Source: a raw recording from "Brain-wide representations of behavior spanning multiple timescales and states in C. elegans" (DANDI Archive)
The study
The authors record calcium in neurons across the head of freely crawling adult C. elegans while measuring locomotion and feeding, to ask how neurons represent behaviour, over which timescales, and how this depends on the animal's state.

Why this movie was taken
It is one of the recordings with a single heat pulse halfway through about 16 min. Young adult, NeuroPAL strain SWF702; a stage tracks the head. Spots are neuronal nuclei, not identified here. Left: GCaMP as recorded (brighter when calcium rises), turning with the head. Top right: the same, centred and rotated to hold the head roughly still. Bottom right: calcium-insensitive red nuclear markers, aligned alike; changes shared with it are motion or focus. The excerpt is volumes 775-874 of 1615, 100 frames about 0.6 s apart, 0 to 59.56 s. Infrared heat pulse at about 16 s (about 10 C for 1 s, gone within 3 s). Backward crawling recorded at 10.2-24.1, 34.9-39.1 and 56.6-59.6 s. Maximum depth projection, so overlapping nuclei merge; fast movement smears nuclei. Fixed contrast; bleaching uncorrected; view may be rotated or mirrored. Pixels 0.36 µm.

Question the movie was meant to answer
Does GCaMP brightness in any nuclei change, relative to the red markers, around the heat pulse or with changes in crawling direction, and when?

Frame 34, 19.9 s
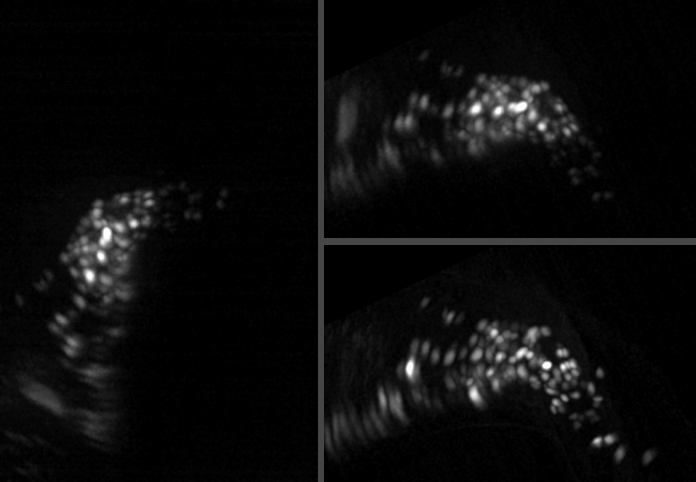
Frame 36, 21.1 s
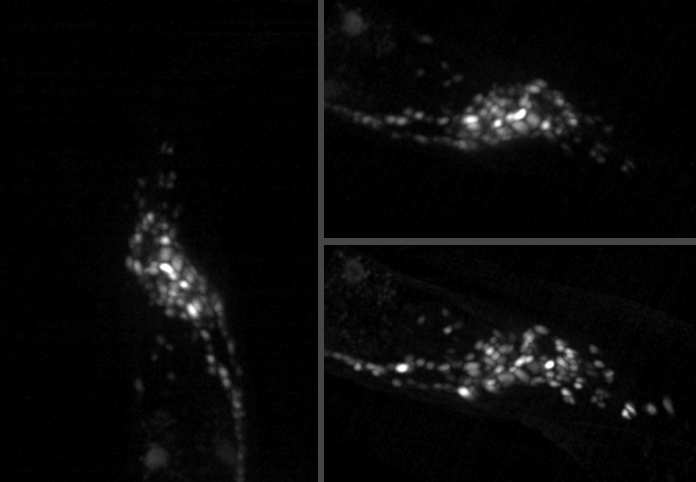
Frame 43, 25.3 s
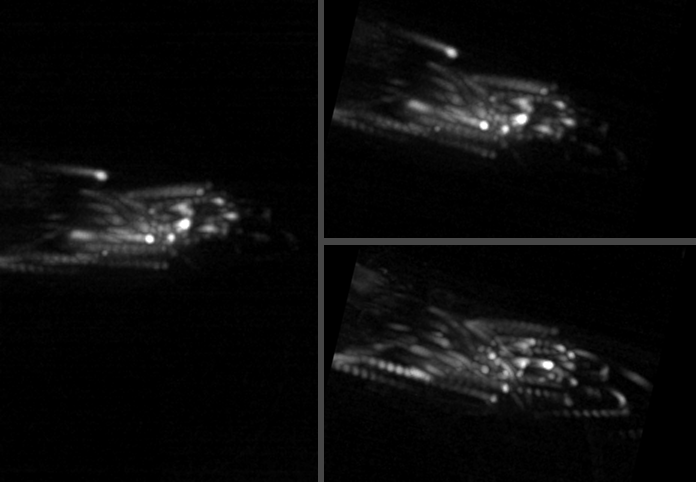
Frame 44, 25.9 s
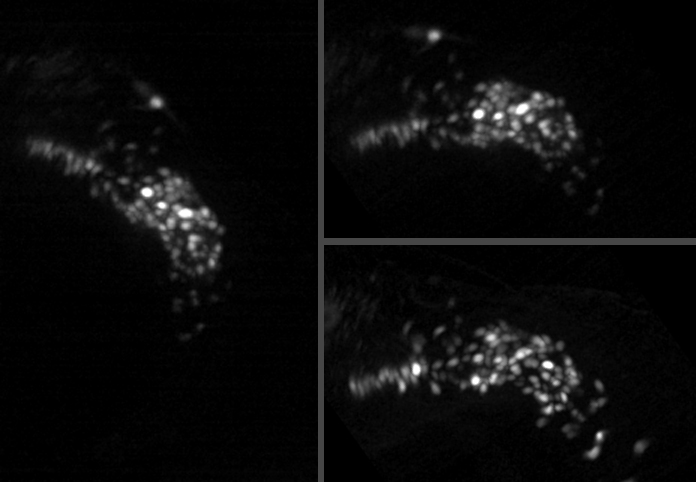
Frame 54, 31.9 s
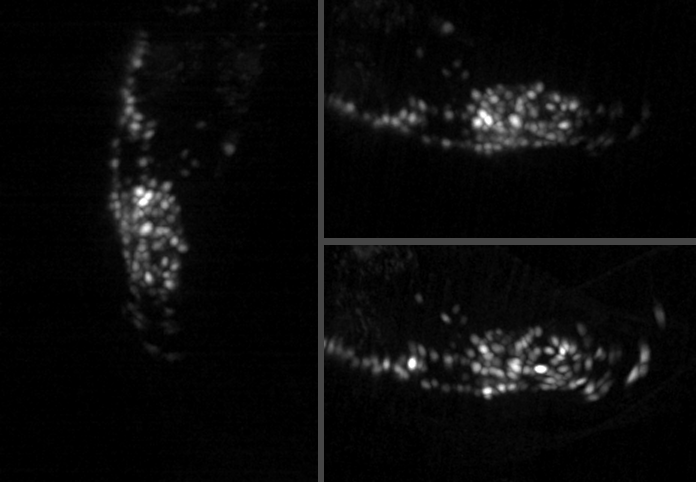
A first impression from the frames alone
Isolated posterior cell fires one large calcium transient late in the reversal, about 6 s after the heat pulse. Seen: a dim spot present at 21.7 s jumps several-fold within one volume, stays high from 22.9 to 24.1 s, shows thin extensions, falls to about a third of peak by 27.1 s and is dim by 31.9 s. There is no matching red change, and no other cell changes so abruptly. Established: the head mesodermal cell lies in this region, has long processes and fires with the defecation cycle. Inference: this may be that non-neuronal cell, which would expose body rhythms in a recording meant for neurons. The single event, its timing late in a reversal and its rather quick decay leave identity and trigger open. A similar flash in an unheated worm argues that heat is not required.

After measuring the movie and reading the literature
Gut-rhythm cell probably flashes in a brain recording
In 4 of 6 worms, one of them never heated, a single cell behind the brain flashed once; in two of these four a measured calcium rise in the front of the gut came about 2 to 3 seconds earlier, the order known for the head mesodermal cell in each defecation cycle, but the cell's identity was not tested.

Two tests would settle the cell's identity and neither can be run on these clips: a cell marker or NeuroPAL colours, and the period over the full 16 minutes. What follows is therefore an inference from position, shape and sequence.

The flash is real. A dim cell behind the main ganglia, on the side away from the ventral nuclear string, sits at 89 +/- 9 units until 21.7 s, jumps to 686 at 22.3 s, peaks above 816 (clipped) by 24.1 s, is at one third of peak at 27.1 s and near baseline by about 37 s. The red trace does rise, by 6% of the green rise, and by 5-7% in each worm that flashes, as crosstalk would. Four of six worms show such a flash, one of them unheated. Projection cannot create it, though it hides depth.

The first reader guessed the head mesodermal cell, a non-neuronal cell that fires with the defecation rhythm. The movie holds a link to that rhythm. A large nucleus at the front of the gut, with steady red signal, goes from a green/red ratio of about 0.3 to 2.26 at 20.5 s and is nearly back when the cell fires. The unheated worm shows the same order: gut at 40.3-41.5 s, cell bright by 43.3 s. So the order is measured in two of four flashes. A third shows it by eye, with weak numbers; in the fourth the gut was out of view. In print, a gut wave is followed about three seconds later by a spike of about 12-fold in this cell and its processes (PMC10349088).

Three results go against the reading. The decay is several times faster than published. Two of six worms show no flash in 59.6 s, longer than the published 50 s period. One of these, rec_16049377, has a gut rise at 41.5 s with no flash after it. I hold the identity at about 85%.

Heat is not necessary, since the unheated worm flashes, and not sufficient, since two of five heated worms do not. The three heated worms that flash do so 6.3 to 8.7 s after the pulse; by chance this has a probability of 1-6%, with criteria chosen afterwards. Touch, vibration and blue light are known to reset this clock. That is a hint, not a finding.

The biology is known. What remains is practical: in four of six worms, a recording made for neurons also shows what is probably a readout of the gut clock. The source paper could not be opened, so it may mention this.

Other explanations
1. A neuron driven directly by heat. Against: present in the 1 unheated worm, absent in 2 of 5 heated ones, several seconds late, very little red. About 4%.
2. AVL or another defecation neuron, which would also follow the gut. Against: AVL spikes are about 2-fold in the published data; AVL lies near the nerve ring (established knowledge); the red marker is nearly absent. For: the half-decay here (1.9-2.7 s) is nearer the AVL value (4.63 s) than the hmc value (9.55 s). About 5%.
3. Another non-neuronal cell, or a signal of reversal end. The main flash starts 1.8 s before the reversal ends, but rec_16049389 fires about 5 s after one reversal and before the next, and rec_16049385 and rec_16049392 fire 3-4 s and over 15 s before theirs end. Reversals are loosely coupled to the defecation cycle in print. About 5%.
4. Motion, focus, bleaching, projection. Excluded as the cause of the rise by the low red signal and steady neighbours; red changes by 5-7% of green, as crosstalk. Under 1%.
5. Heat shifts or triggers the cycle (compatible with hmc identity): 3 of 5 heated worms fire 6.3-8.7 s after the pulse, 2 of 5 do not fire. About 15%; see novel_case.

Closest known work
Nearest: PMC10349088 (passages opened). Same: gut wave, about 3 s later an hmc spike in body and processes, averaging 12-fold, no true red change. Differs: hmc-targeted imaging, slower half-decay, a spike expected each cycle. Left as new: only that the event is visible in a crawling worm's neuron-targeted whole-brain recording.
PMC4657007 (passages opened). Backward motion peaks between the two body contractions, forward motion follows expulsion; touch and vibration reset the cycle, and blue light either induces a cycle or delays it by one period. No heat result seen in the passages.
PMC13277833 (passages opened). Repeated ASH stimulation lowers defecation rate; no hmc passage returned.
PMC9120479 (abstract only). AVL and DVB spikes in the defecation program.
PMC12377808 (abstract only). hmc fate.

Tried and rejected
An automatic large-blob detector (morphological opening) failed: it picked smeared ganglia, so gut signals were read at a red-anchored nucleus. The unanchored gut ratio in rec_16049389 is noisy: it reaches 2-4 in several frames with no gut flash, so only the raised green at frame 36 (55, against at most 30 at the picked places in frames 20-35) is used, and only as weak support. In rec_16049385 the gut was mostly out of view and the ratio then tracks the flashing cell itself. Several hand seeds in rec_16049377 missed the cell (values 2-31), including 40.3-42.7 s; the cell was found again at 43.3-45.8 s at 55-98 units, so a spike lasting several seconds would have been seen. Gut signals in rec_16049384 were not measured. The anterior contraction was not measured because head bending dominates. A search for heat-induced defecation found no relevant result.

